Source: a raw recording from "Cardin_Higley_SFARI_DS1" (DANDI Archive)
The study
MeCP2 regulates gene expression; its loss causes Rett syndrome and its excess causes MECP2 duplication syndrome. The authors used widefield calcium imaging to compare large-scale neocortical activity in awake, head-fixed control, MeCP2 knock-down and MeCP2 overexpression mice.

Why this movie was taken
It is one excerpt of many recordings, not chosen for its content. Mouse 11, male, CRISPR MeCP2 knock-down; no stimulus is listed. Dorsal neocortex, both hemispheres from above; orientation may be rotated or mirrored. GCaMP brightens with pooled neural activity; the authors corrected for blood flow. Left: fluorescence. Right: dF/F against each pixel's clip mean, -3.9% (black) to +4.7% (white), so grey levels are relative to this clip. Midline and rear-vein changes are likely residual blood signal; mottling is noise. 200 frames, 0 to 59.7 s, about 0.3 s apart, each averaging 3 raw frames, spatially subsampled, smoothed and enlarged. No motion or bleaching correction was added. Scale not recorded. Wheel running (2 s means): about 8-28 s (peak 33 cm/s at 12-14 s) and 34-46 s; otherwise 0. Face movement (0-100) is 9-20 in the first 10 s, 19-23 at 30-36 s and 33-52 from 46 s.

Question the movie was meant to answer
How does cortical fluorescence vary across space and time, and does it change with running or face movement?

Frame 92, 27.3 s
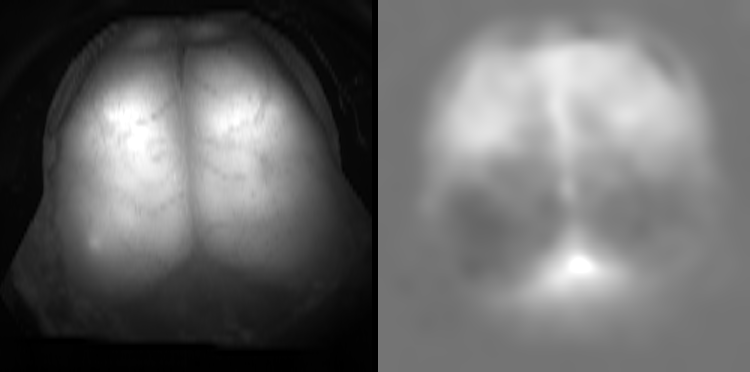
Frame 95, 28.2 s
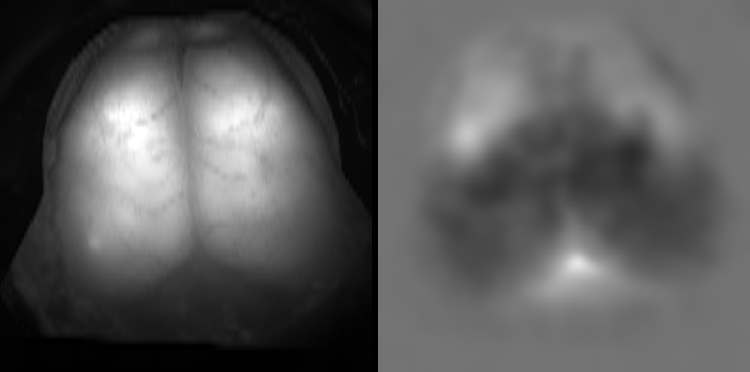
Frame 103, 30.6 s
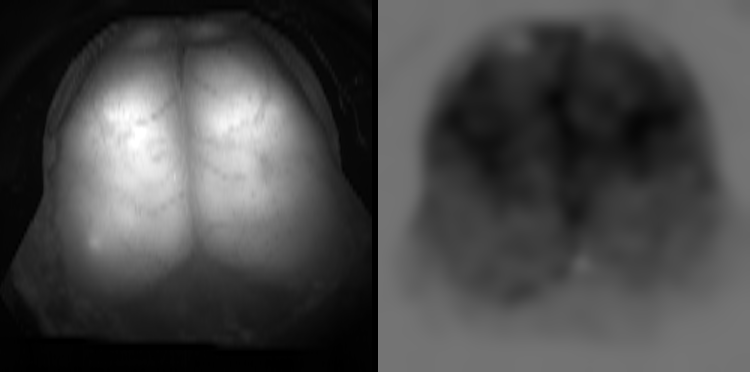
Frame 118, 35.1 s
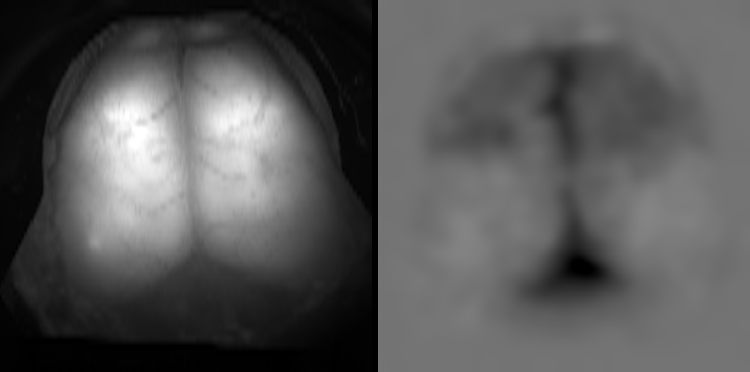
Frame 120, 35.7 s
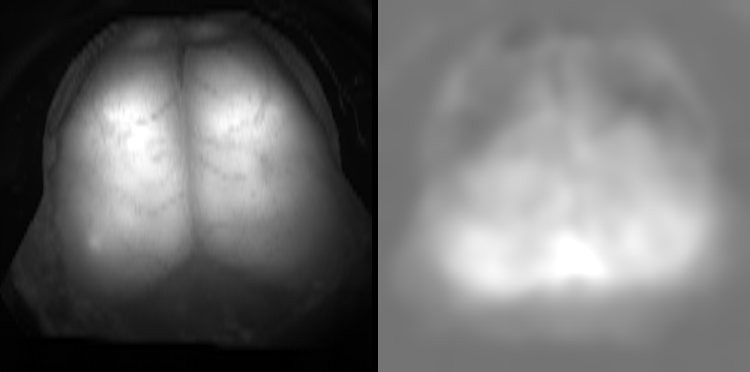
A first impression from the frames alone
Anterolateral cortex becomes active as the rest of the dorsal cortex falls quiet, at both run endings and again at rest. The frames show anterolateral patches raised on both sides while central and posterior areas drop below their clip average within about a second. This happens as both runs end and again about 6 s after the second run. Established work reports that anterior motor cortex can brighten when spontaneous walking stops, but it does not predict the same split in a mouse already at rest. I infer a shared network state linked to face, mouth or forelimb actions, with active withdrawal of drive from limb and visual areas; stopping would be one way to enter it. Residual blood signal is a poor sole cause, because the midline and rear vein do not follow the oblique lateral border and the vein stays bright through opposite cortical patterns.

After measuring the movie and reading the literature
Front-side cortex outlasts a cortex-wide drop
In one recording of one mouse, front-side cortical patches on both sides brightened and then dimmed about half a second to one second later than the rest of the cortex, at both stops from running and once clearly at rest, but five stops in other recordings lacked the brightening and its cause was not tested.

The tests that would decide the cause cannot be run: no face or paw events at frame rate, no calcium-independent channel, no silencing. What follows is a description plus inference.

The split is present at all three main events of this movie. As both runs end, bilateral anterolateral patches brighten and central and posterior cortex then darkens; the same map returns at 52.2-52.8 s with the wheel at zero. Anterolateral signal rises from 0.92 to 3.58%, 1.26 to 3.48% and 0.52 to 1.33%. Event maps correlate 0.89-0.95 with veins masked. Two later events are partial. The left fluorescence panel, referenced to each event's own preceding seconds, shows the same opposite changes, so the clip-mean reference did not create them; motion and repeated frames did not either.

The wording overstates opposition. Strictly raised front with lowered back lasts three frames at stop 1 and one at stop 2, and the two regions correlate at 0.80. Posterior cortex falls first, the front 0.5-1 s later and deeper.

Across seven stops in four movies, posterior cortex falls at seven, but the frontal flare occurs at two, both in this clip; the same mouse's second recording has none in two. Stopping is therefore not sufficient, and the two parts are separable. Weaker frontal-outlasting frames appear in mouse 12 at or near rest, and brief frontal-led frames in a control that never runs. These are hand-aligned resemblances, not replications, and they give no support to a genotype effect.

My best reading, about 55%, is a cortex-wide decay as running or arousal ends plus an orofacial or forepaw action that recruits frontal motor cortex. Face movement is high around the events, but the association is weak (rho 0.36, circular p 0.10), absent as a significant trend at rest, and two high-face bins lack the split. Active withdrawal of drive is unsupported.

Blood signal remains a serious doubt. Lagged posterior, vein and midline traces predict 46% of event variance, though peaks five or more times the quiet residual remain. The correction cannot be verified from the single channel.

The nearest opened paper reports raised anterior M2 during and after spontaneous stops. Others show frontal activity around licking or forelimb pulls. What is left as new is modest: one mouse, one recording, a matching event at rest and a back-before-front decay. No paper from this dataset was found.

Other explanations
1. Residual blood signal or unequal vascular delay as main cause, about 15%. For: the record names only 470 nm and says raw frames were used, so correction cannot be verified; lagged posterior, vein and midline traces fitted outside events predict 46% of event AL variance; deep AL troughs 2-3 s after the peak suit delayed absorption. Against: residual AL peaks of 3.0, 2.2 and 1.9 against a quiet residual SD of 0.36. A partial blood contribution, especially to the drops, is likely.
2. General decay order with AL slowest, about 15%. For: posterior falls at 7 of 7 stops, and AL falls less in the same mouse's second movie (contrast 1.47) and in mouse 404 (1.24). Against: no AL rise is predicted.
3. Frontal activity tied to stopping itself, about 10%. For: 2 of 2 stops here; stop windows rank p about 0.01, chosen after viewing. Against: 0 of 5 other stops; same map at wheel zero. Wheel times are 2 s means.
4. Motion, clip-mean or display artefact, below 3%.

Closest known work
NEAREST: PMC10120783 (opened, passages read). Widefield GCaMP6f, head-fixed mice: in spontaneous stopping, walk-level increases persist with further increases in the most anterior M2 nodes; anterior M2 stays raised in the 3 s after. The Fig. 4D caption suggests it is plotted; figure not viewed. Same: frontal activity at self-chosen stops. Differs: averages over hundreds of events, anterior M2 focus, no described posterior drop alongside, no matching event at rest. LEFT AS NEW: one mouse's same-map rest event and the back-before-front order of decay.
PMC8285666 (opened, passages): after training, ALM stays active before licking in quiet trials while other areas return to baseline; orofacial tjM1/S1 is transiently deactivated. Same: frontal activity separating from other dorsal areas. Differs: cued task; orofacial cortex is the suppressed part.
PMC10255067 (opened, passages): ALM neurons modulated at spontaneous licks and forelimb pulls. Differs: local recordings, no dorsal map.
PMC10645427 (opened, passages): widefield with running and orofacial movement; no matching split in the passages.
PMC7332290 (not opened; abstract only): spontaneous and movement-triggered GCaMP signals.

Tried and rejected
- Motion: rejected, with synthetic-shift control. Repeated frames: none.
- Clip-mean or dF/F display as source: rejected by the left panel.
- AL as a lagged copy of posterior/vein/midline: insufficient, but predicts 46%.
- Stopping as sufficient trigger: rejected, 0 of 5 other stops. The AL rise of 2.00 found after the same mouse's 46 s stop is at 49.8 s, with posterior also rising as running resumes, so not counted.
- Face movement as linear driver: not established.
- Template correlation alone: rejected as detector, because it exceeds 0.6 at low amplitude in all five other movies.
Limits: ROI masks come from the two stop events, so their contrast there is partly selected; the rest event was not used. Other mice were aligned by hand on the rear vein. Wheel and face are 2 s means.

